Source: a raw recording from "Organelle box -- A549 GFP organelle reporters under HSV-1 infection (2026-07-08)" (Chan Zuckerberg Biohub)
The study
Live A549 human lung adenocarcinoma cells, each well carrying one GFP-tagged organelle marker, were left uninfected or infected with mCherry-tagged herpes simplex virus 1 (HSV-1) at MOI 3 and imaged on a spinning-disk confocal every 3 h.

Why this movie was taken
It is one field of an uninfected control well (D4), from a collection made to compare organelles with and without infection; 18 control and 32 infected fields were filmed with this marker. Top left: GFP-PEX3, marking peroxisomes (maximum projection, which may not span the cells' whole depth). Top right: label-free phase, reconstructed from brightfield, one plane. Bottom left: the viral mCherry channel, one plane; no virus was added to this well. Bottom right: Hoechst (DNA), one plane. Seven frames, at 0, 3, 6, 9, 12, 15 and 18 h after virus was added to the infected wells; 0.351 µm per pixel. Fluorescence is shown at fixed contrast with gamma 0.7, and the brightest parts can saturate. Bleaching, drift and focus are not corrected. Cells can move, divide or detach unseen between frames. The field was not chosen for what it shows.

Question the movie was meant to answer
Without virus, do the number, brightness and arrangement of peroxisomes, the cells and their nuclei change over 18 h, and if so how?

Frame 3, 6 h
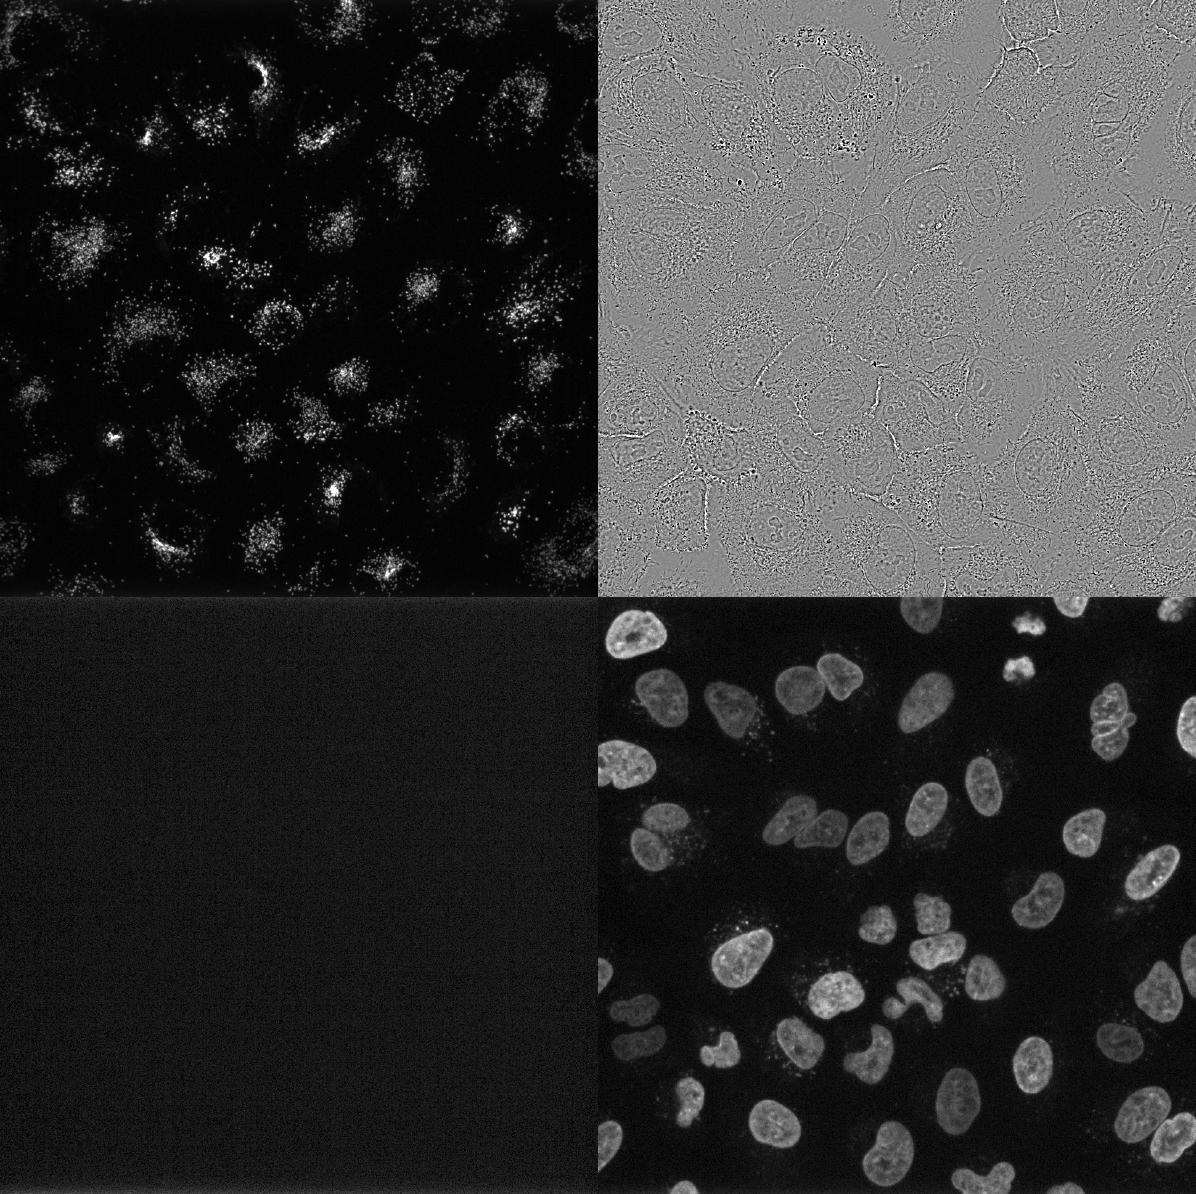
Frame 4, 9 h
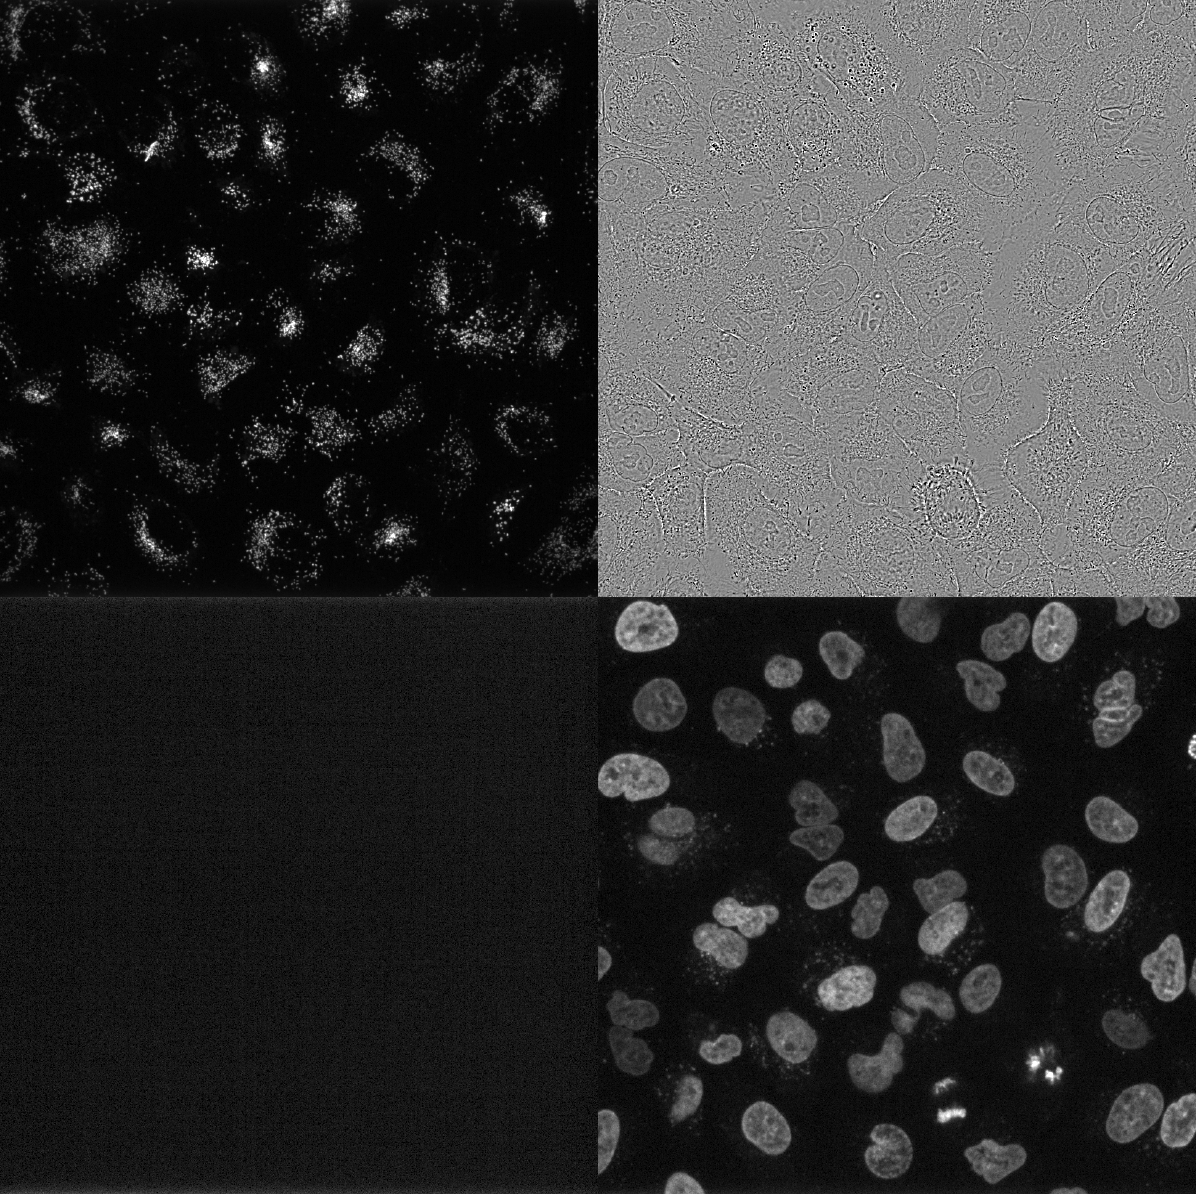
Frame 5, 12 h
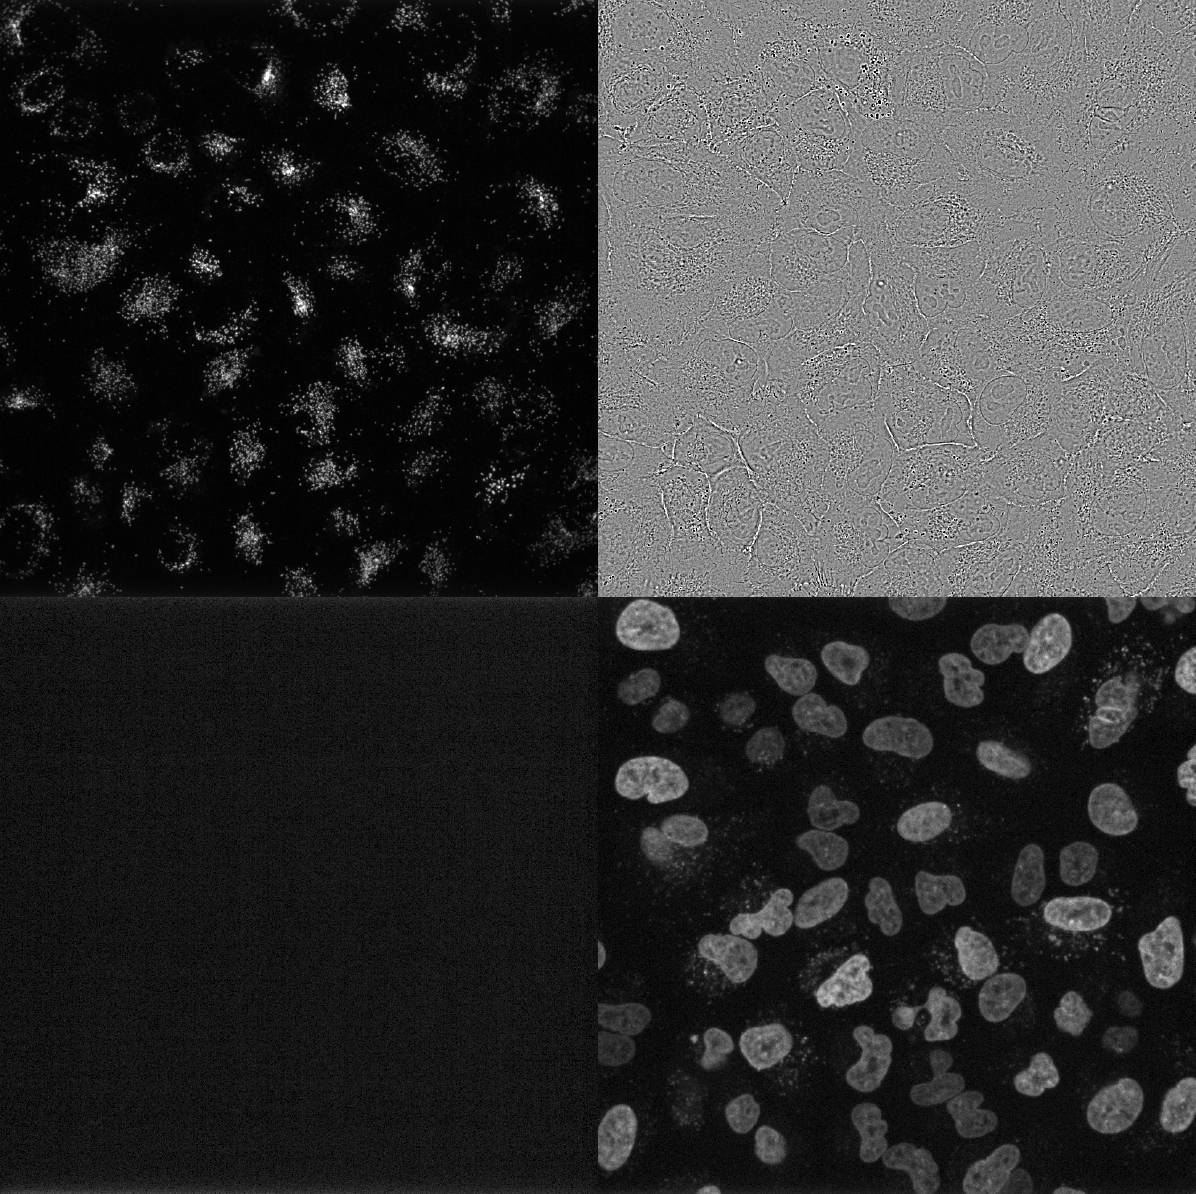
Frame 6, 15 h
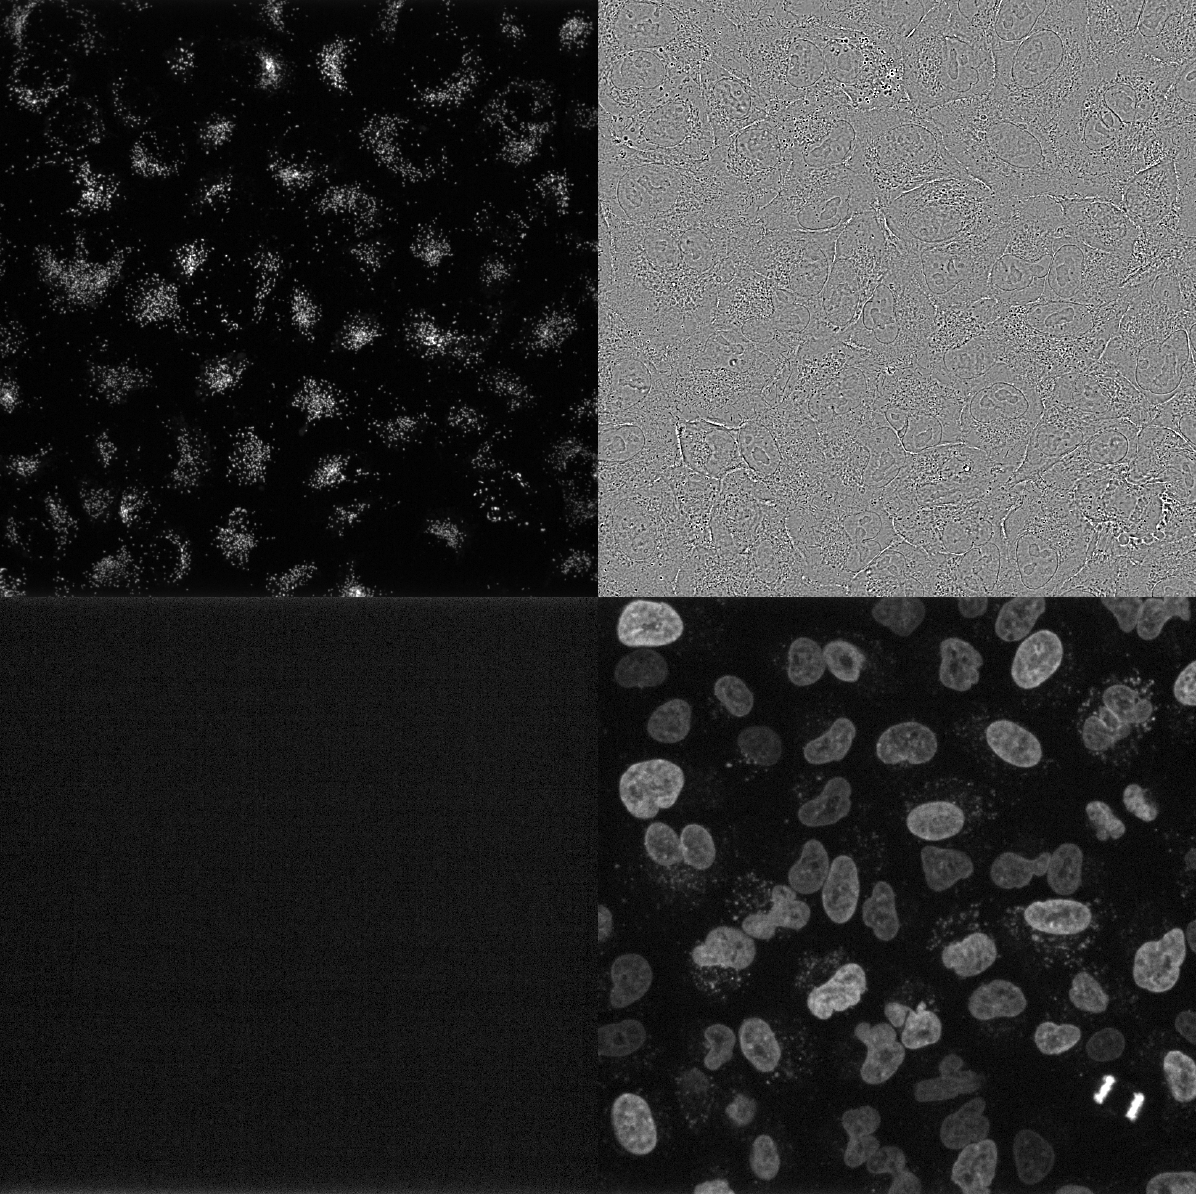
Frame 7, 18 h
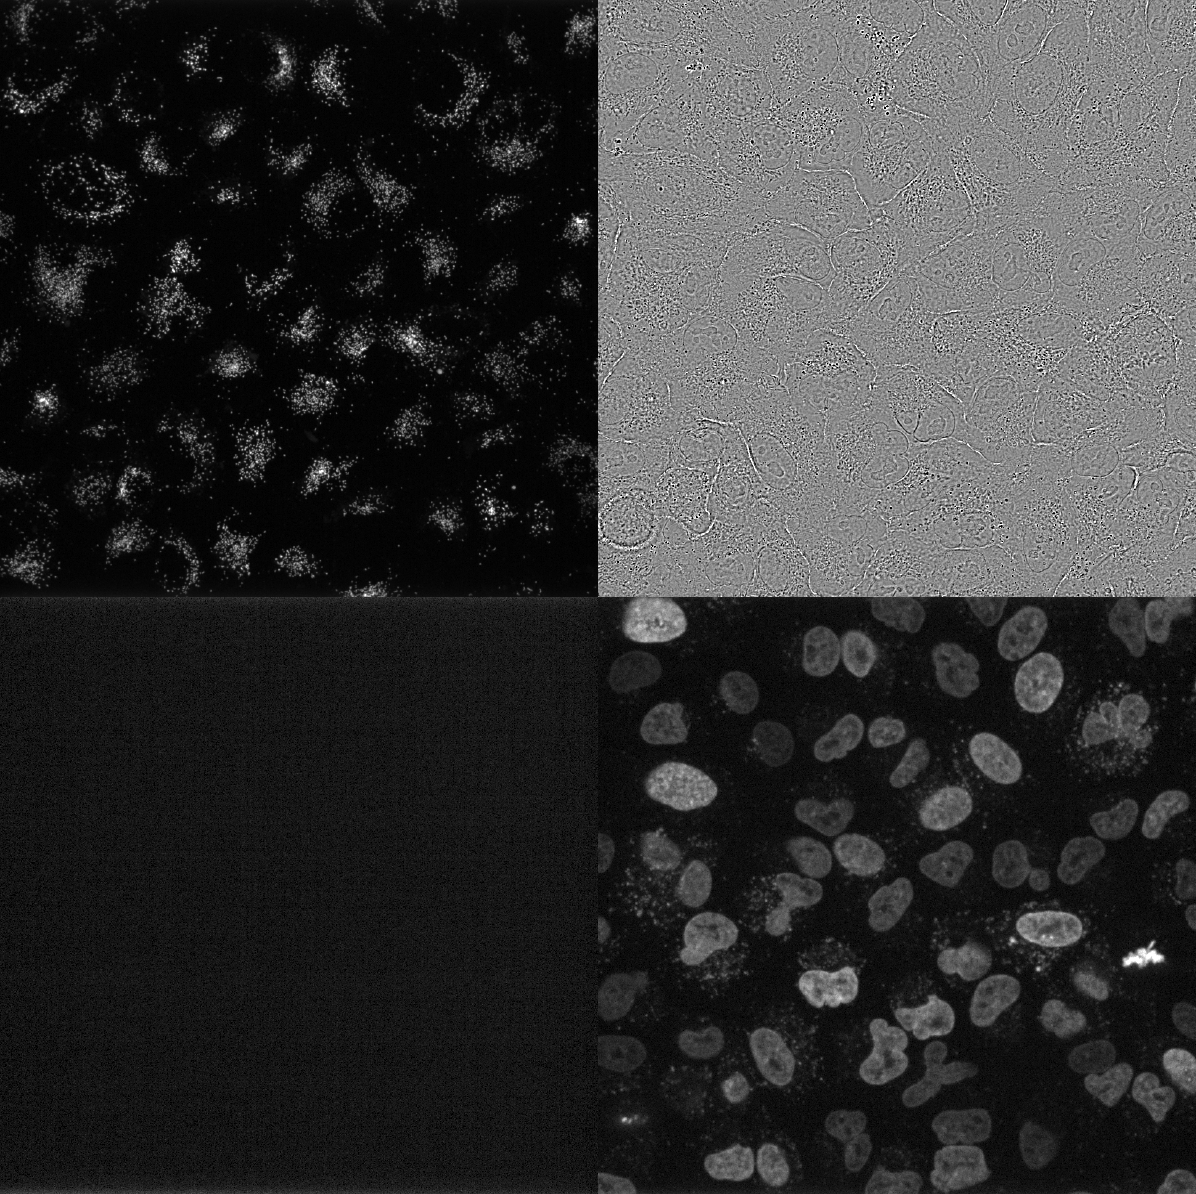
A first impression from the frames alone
Sister cells repeatedly receive unequal shares of peroxisomes, and the imbalance lasts at least 3 h. Seen, with values from the notes: in three captured divisions about 70-80% of visible GFP-PEX3 lay with one daughter, and the imbalance was still present 3 h later. A fourth pair kept about a 2.4-fold difference after the fainter sister regrouped its dots. Known: in HEK293 and HeLa cells, peroxisomes cluster at both spindle poles, which is proposed to equalise inheritance (PMC2633614). Inference: partitioning in this A549 line may be passive and biased by the lopsided interphase cluster, leaving sisters with different peroxide and lipid-oxidation capacity. The projection may miss part of a rounded cell.

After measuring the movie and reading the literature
Some dividing cells share peroxisomes unequally
In 6 of 19 divisions followed in four films of uninfected human lung cancer cells, one daughter ended up with about 70-80% of the visible peroxisome signal (at most 69% of the countable dots), while most other divisions were closer to equal; part of the difference may be brightness or focus and not number.

The decisive test, full-depth totals for each sister, cannot be run on these movies, so unequal peroxisome number is inferred from a maximum projection.

What is seen: in 6 of 19 measurable divisions in four uninfected fields, one daughter held 0.70-0.79 of projected GFP-PEX3 intensity after division. Four of the six are the first reader's pairs; two lie in other fields (2 of 12 there; none of 6 in field_A_4_6). B, C and F stayed unequal for 3-6 h, a14 and E for 3 h (E measured from anaphase); d9, in the last frame, could not be followed. Sister nuclei were mostly similar in size.

What speaks against: three more divisions in the reader's field were near equal and went unmentioned. C's anaphase frame does not show the claimed imbalance. Rounded cells can lose half or more of their projected signal (C: 206, 97, then 241). By resolved-dot count no pair of 18 reaches 0.70; the six high pairs give 0.56-0.69. Isolated dots are brighter in the richer sister of C, F, d9 and B, most in C (2.5x), so depth, focus or PEX3 per peroxisome may contribute there. Only E and a14 combine unequal counts (43 v 19; 64 v 30) with no brighter dots in the richer sister. The projection could therefore have produced part of the effect, and possibly most of it in C and F, but it is a poor explanation of E and a14.

What it may mean: count shares scatter about twice as widely as independent sorting predicts (RMS 0.113 against 0.055). Clumped, uncounted sharing is the simplest reading, though uneven detection widens scatter too. The proposed cause, a lopsided interphase cluster, fits the three traceable main-movie mothers, without near-equal controls. Passive partitioning as such, and any metabolic difference between sisters, are untested. True sisters were not measurably more alike than shuffled daughters (p = 0.28), but 18 pairs give little power.

Prior work makes the finding ordinary in kind. PMC12033372 (opened) already reports asymmetric total peroxisome content in a subset of mammary epithelial divisions. PMC2633614 (opened) argues that pole clustering ensures equal numbers, without sister ratios in the passages read; the near-equal majority here is compatible with it. No paper accompanies the dataset. What is left is a measured spread in one more cell line with a different marker. Sum-intensity totals and cell volumes from the archive's 3D stacks across its 18 control fields would confirm or remove it.

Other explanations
1. Projection, depth or focus loss. For: mitotic cells can lose half or more of their signal; the poorer sister's dots are dimmer in C and F, as if it lay partly outside the projected depth. Against: intensity ratios are steady in flattened daughters for 3-6 h; E and a14 have equal dot height but unequal counts. Main cause of the whole pattern: about 0.2; substantial contribution in C and F: about 0.5.
2. More PEX3 per peroxisome in one sister. Same brightness evidence, and count shares below intensity shares. Main driver: about 0.1.
3. Unequal cell size with equal concentration. For: d9's richer sister has 0.57 of nuclear area and 0.65 of Hoechst. Against: nuclear shares near 0.50 in B, C, E and a14. F's richer sister has the smaller segmented nucleus, probably incompletely segmented. Volume unmeasured. About 0.15.
4. Wrong sister or a neighbour's dots. For: 3 h gaps; B's later frames are at the image edge. Against: C and E sisters stay adjacent; nearest-nucleus assignment agrees for B, C, E, a14 and d9, but not F. Explains all: below 0.05.
5. Regulated asymmetric inheritance. No fate, age or polarity marker; shares look continuous. About 0.05.
6. Selection of striking pairs. Partly true: 4 of 6 here against 2 of 12 elsewhere (Fisher p = 0.11, a check, without D); three near-equal pairs were omitted.

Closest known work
PMC12033372 (passages opened; Nat Commun 2025): nearest. It states that total peroxisomal content of the mother cell was asymmetrically apportioned in a subset of luminal and basal mouse mammary epithelial divisions (Supplementary Fig. 2d, not seen), using sum-intensity z-projections and each daughter's share of the pair total. Same: unequal total peroxisome inheritance in a subset of epithelial divisions. Different: primary mouse cells, matrix SNAP tag, full stacks; it also shows age selection and fate effects. Left as new here: only the cell line, the PEX3 marker and a measured spread over 18-19 divisions.
PMC2633614 (passages opened): spindle-pole clustering in HEK293 and HeLa, in NIH3T3 only in late anaphase and telophase; says this can ensure equal numbers, and that stochastic distribution was the common earlier view. No sister ratios in the passages read.
PMC6664238 (passages opened): review; peroxisomes at spindle poles; PEX11b loss mislocalises them.
PMC5888202 (passages opened): cites the epidermal PEX11b work; that paper, PMC5333555, could not be opened.
PMC12706016, PMC12322191 (abstracts only): unequal mitochondrial inheritance.

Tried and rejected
Mitotic-frame shares were not used as primary evidence (signal loss, tilted spindles). Nearest-nucleus assignment failed for F (lobed nucleus) and a6 (no nucleus matched to one sister). Dot counts are a lower bound because of crowding. Not measured because sisters were unclear or at an edge: two neighbouring mitoses, a ring prometaphase and a left-edge anaphase in field_D_4_5, and three events in field_A_4_5; including them could change the 6 of 19. The count chi-square treats dots as independent and perfectly detected, so it is a yardstick and not proof of clumping. Tests that cannot be run here: full-depth totals, cell volume, spindle position, a second peroxisome marker, peroxide or lipid readouts. Near-equal pairs also stayed near equal on follow-up (a5 0.54, a6 0.53, a13 0.50); d11 stayed at 0.65. Field-wide bleaching affects both sisters alike and cannot by itself make a ratio; local focus or depth differences can.

